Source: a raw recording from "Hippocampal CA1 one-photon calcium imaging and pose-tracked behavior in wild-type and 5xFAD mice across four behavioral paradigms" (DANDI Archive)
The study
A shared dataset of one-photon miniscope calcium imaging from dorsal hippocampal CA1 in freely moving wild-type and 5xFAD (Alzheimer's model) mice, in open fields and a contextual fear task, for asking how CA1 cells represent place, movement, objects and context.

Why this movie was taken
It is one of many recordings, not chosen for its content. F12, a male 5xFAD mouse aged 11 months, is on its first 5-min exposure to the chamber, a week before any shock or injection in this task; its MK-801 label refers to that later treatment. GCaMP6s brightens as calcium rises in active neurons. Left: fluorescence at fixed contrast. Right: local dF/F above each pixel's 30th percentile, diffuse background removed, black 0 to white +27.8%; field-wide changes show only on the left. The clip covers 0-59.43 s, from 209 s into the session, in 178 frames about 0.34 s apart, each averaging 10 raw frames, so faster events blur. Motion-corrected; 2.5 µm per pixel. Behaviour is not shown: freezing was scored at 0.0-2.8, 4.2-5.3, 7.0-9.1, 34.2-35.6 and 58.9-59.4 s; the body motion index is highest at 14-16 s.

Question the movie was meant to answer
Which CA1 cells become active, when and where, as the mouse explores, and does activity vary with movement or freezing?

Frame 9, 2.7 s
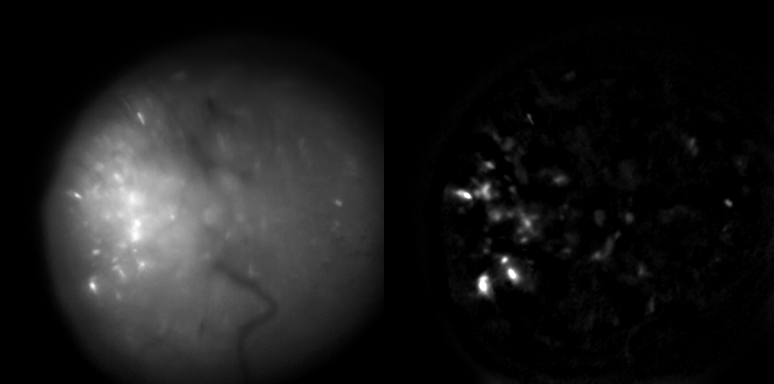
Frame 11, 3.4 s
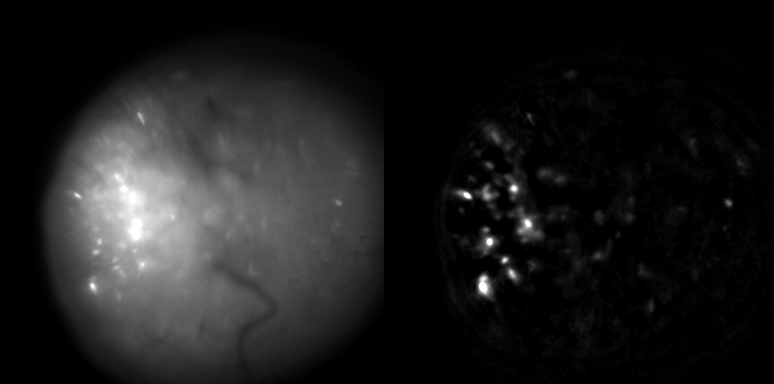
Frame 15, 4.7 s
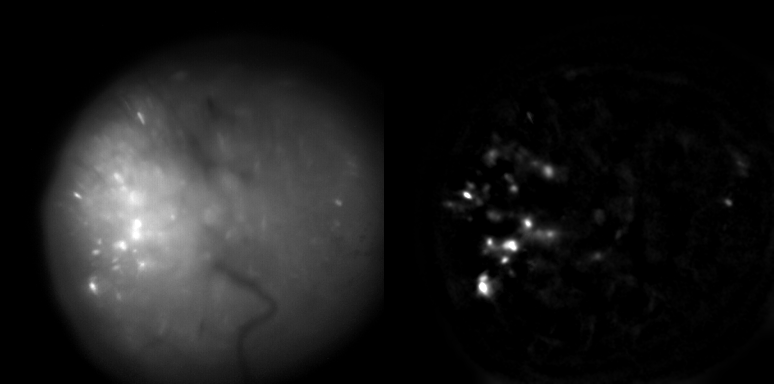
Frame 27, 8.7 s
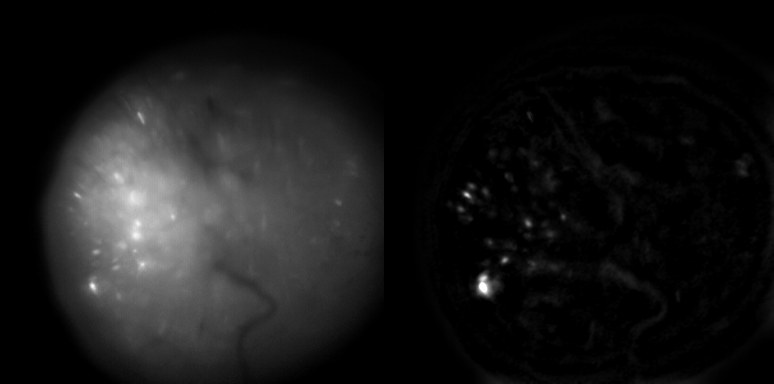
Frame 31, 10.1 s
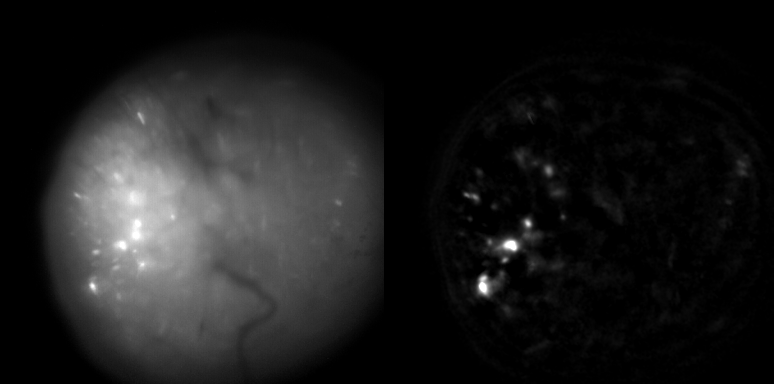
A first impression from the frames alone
CA1 source holds a roughly 30 s calcium plateau, then declines about ten times more slowly than an ordinary transient. Seen: the source is nearly dark at 0.0 s, rises from 1.0 s during freezing, and stays at the top of the display through movement, freezing, the 25 s surge and the lull. It shrinks from about 35 s and is nearly gone from dF/F by 41.6 s. Earlier measurements in the notes give a flat raw plateau and a decay time constant near 17 s. Established: GCaMP6s after a burst clears in about a second or a few seconds, and place-cell firing normally varies as the mouse moves. Inference: sustained firing that winds down, impaired calcium clearance, amyloid-related hyperactivity, a dying cell or a labelled astrocyte. The decline begins around the 34.2-35.6 s freezing bout but does not reverse when freezing ends. Its level is the opposite of place-like activity, so this is the strongest single-cell anomaly in the clip.

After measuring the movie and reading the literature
A hippocampal cell stays calcium-bright for half a minute
In one Alzheimer's-model mouse, one cell-sized spot in the hippocampus stayed at nearly constant high calcium for about 31 seconds, then faded about ten times more slowly than a spot beside it; a clearly slow fade was also seen in a cell of one healthy mouse.

What could not be tested comes first: cell type, spikes, indicator load and whether the event recurs. This report rests on one source of 64, in one clip.

Most sources in this CA1 field brighten briefly, with a median of 3.7 s above half maximum. One at the edge of the cluster climbs over 2.4 s during freezing, holds nearly constant calcium until 34 s through movement and stillness, then fades with a time constant of 14-18 s, depending on the assumed baseline. Pixels that never clip and the surrounding halo agree. Position and width are stable and neighbouring tissue does not follow, so drift, focus and bleaching are poor explanations.

Two details need correcting. The source was not dark at the start but at 55% of plateau, twice its final level. The dF/F baseline, set at 58% of plateau, hides this, and also makes the source vanish at 42.6 s with over half its signal left. And the "touching lobe" is two things. A spot 18 µm away fires ordinary transients with a 1.5 s decay, an internal control showing that the indicator can be fast here. A curved lobe falls with the source but in 3-5 s.

If that lobe is part of the same cell, simple winding-down of firing should slow both alike; a slower soma suggests drive that largely stopped and slow clearance in a heavily loaded cell. I give this 45%, gradual wind-down 23%, astrocyte 12%. Against it, the lobe is flat for its first 0.7 s while the source rises, its decay depends on the background method, and the decay residuals are structured.

The ten-frame averaging, 0.34 s, cannot make a 31 s plateau or 15 s decay, but it hides spikes. The excerpt cuts off what came before and the final baseline. One-photon blur could merge neighbours.

The disease link is not supported. A clear slow decay occurs in two of five other movies, one wild-type (tau 11.0 s) and one 5xFAD (12.2 s); weaker candidates make four of five. Only the 5xFAD one also has a plateau. These were chosen for being long-lasting, and five of ten gave bounded 10-15 s fits, so they show existence and not frequency. Onset of decline at the 34 s freeze is one coincidence; lack of motion coupling has low power.

The record does not mention such cells and no source paper was found. Evoked barrage firing lasts 48 s on average in CA1 slices, and ultralong events occur in GCaMP-loaded cultures. What remains new is one unevoked example in an awake mouse. The decisive next step is the deposited full-session, full-rate trace.

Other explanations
1. Firing that winds down gradually, e.g. a persistently or barrage-firing interneuron, about 23%. For: elongated cell, steady level, structured decay residuals, known 30-50 s firing episodes. Against: faster lobe decay (only if same cell); cell type unknown; no induction period visible, but the clip starts with the level already raised.
2. Astrocyte (CAG is not neuron-specific), about 12%. For: seconds-long rise, tens-of-seconds duration. Against: compact elongated body, no visible bushy halo, flat top.
3. Amyloid-related clearance defect or hyperactivity, about 8%. For: 5xFAD, 11 months. Against: a clear slow decay in wild-type F29; the adjacent spot decays normally; no plaque map. Three 5xFAD and two wild-type mice cannot test frequency.
4. Dying or overloaded cell, about 5%. Against: falls below its starting level, width constant.
5. Overlapping cells or summed ordinary transients, about 5%. For: re-boosts and a neighbour firing alongside. Against: tau far above ordinary decays; late-decay difference image is one compact body.
6. Focus, motion, bleaching or clipping, <2%.
Freezing: decline starts near the 34.2 s bout, one coincidence, untestable. Motion: r=0.05 over 15 bins, low power because the plateau hardly varies.

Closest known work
Nearest: PMC3952511 (opened in part), barrage firing of neurogliaform cells, 47.6 +/- 26.3 s in CA1 slices and 35.7 +/- 10.9 s in neocortex in vivo. Same: tens of seconds of sustained activity. Differs: evoked, patch recording, slice or anaesthetised, identified cells. Left as new: only an unevoked, tens-of-seconds calcium plateau in one unidentified CA1 source of an awake mouse.
PMC9699699 (opened in part): long or strong GCaMP6m expression in cultured neurons gives occasional ultralong calcium events and up to 10-fold wider transients; nuclear accumulation shown for jGCaMP7b. Differs: culture.
PMC6861217 (opened in part): OLM interneuron plateaus in slice outlasting the stimulus by several seconds; shorter.
PMC11265795 (opened in part): AAV-GCaMP hippocampal microwaves crossing neuron groups over dozens of seconds. Differs: one fixed cell, no spread.
PMC6194108 (opening only): barrage firing correlated with astrocyte calcium.
PMC12405281 (opened in part): 5xFAD CA1 miniscope, population measures; no single-cell plateau in passages read.
PMC8775446 (opened in part): CA1 miniscope events modelled as fast rise, slow decay; no plateau in passages read.
PMC6428725 (opened, no matching passage): CA1 interneuron dendrite calcium in awake mice.

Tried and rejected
Display clipping as cause of the flat top. Focus or drift. Onset from darkness at 0 s: a baseline effect of the right panel. Re-boosts as dendritic events of the same cell, suggested by NMF: difference images put the 24 and 29 s events on a separate spot; the 33.5 s re-boost stays on the source. 5xFAD specificity. Coupling to motion (low power). Same cell in S3 (not identifiable). The automatic count of runs >=20 s gives 2-4 per movie in all six but includes noisy sources; it is not a genotype test, though it also shows no 5xFAD excess. A check crashed and was redone as; unbounded fits (F04 (170,173), F20 (153,211), F32 (77,157)) are not used. A last search on nuclear calcium was refused, so that literature is unchecked.

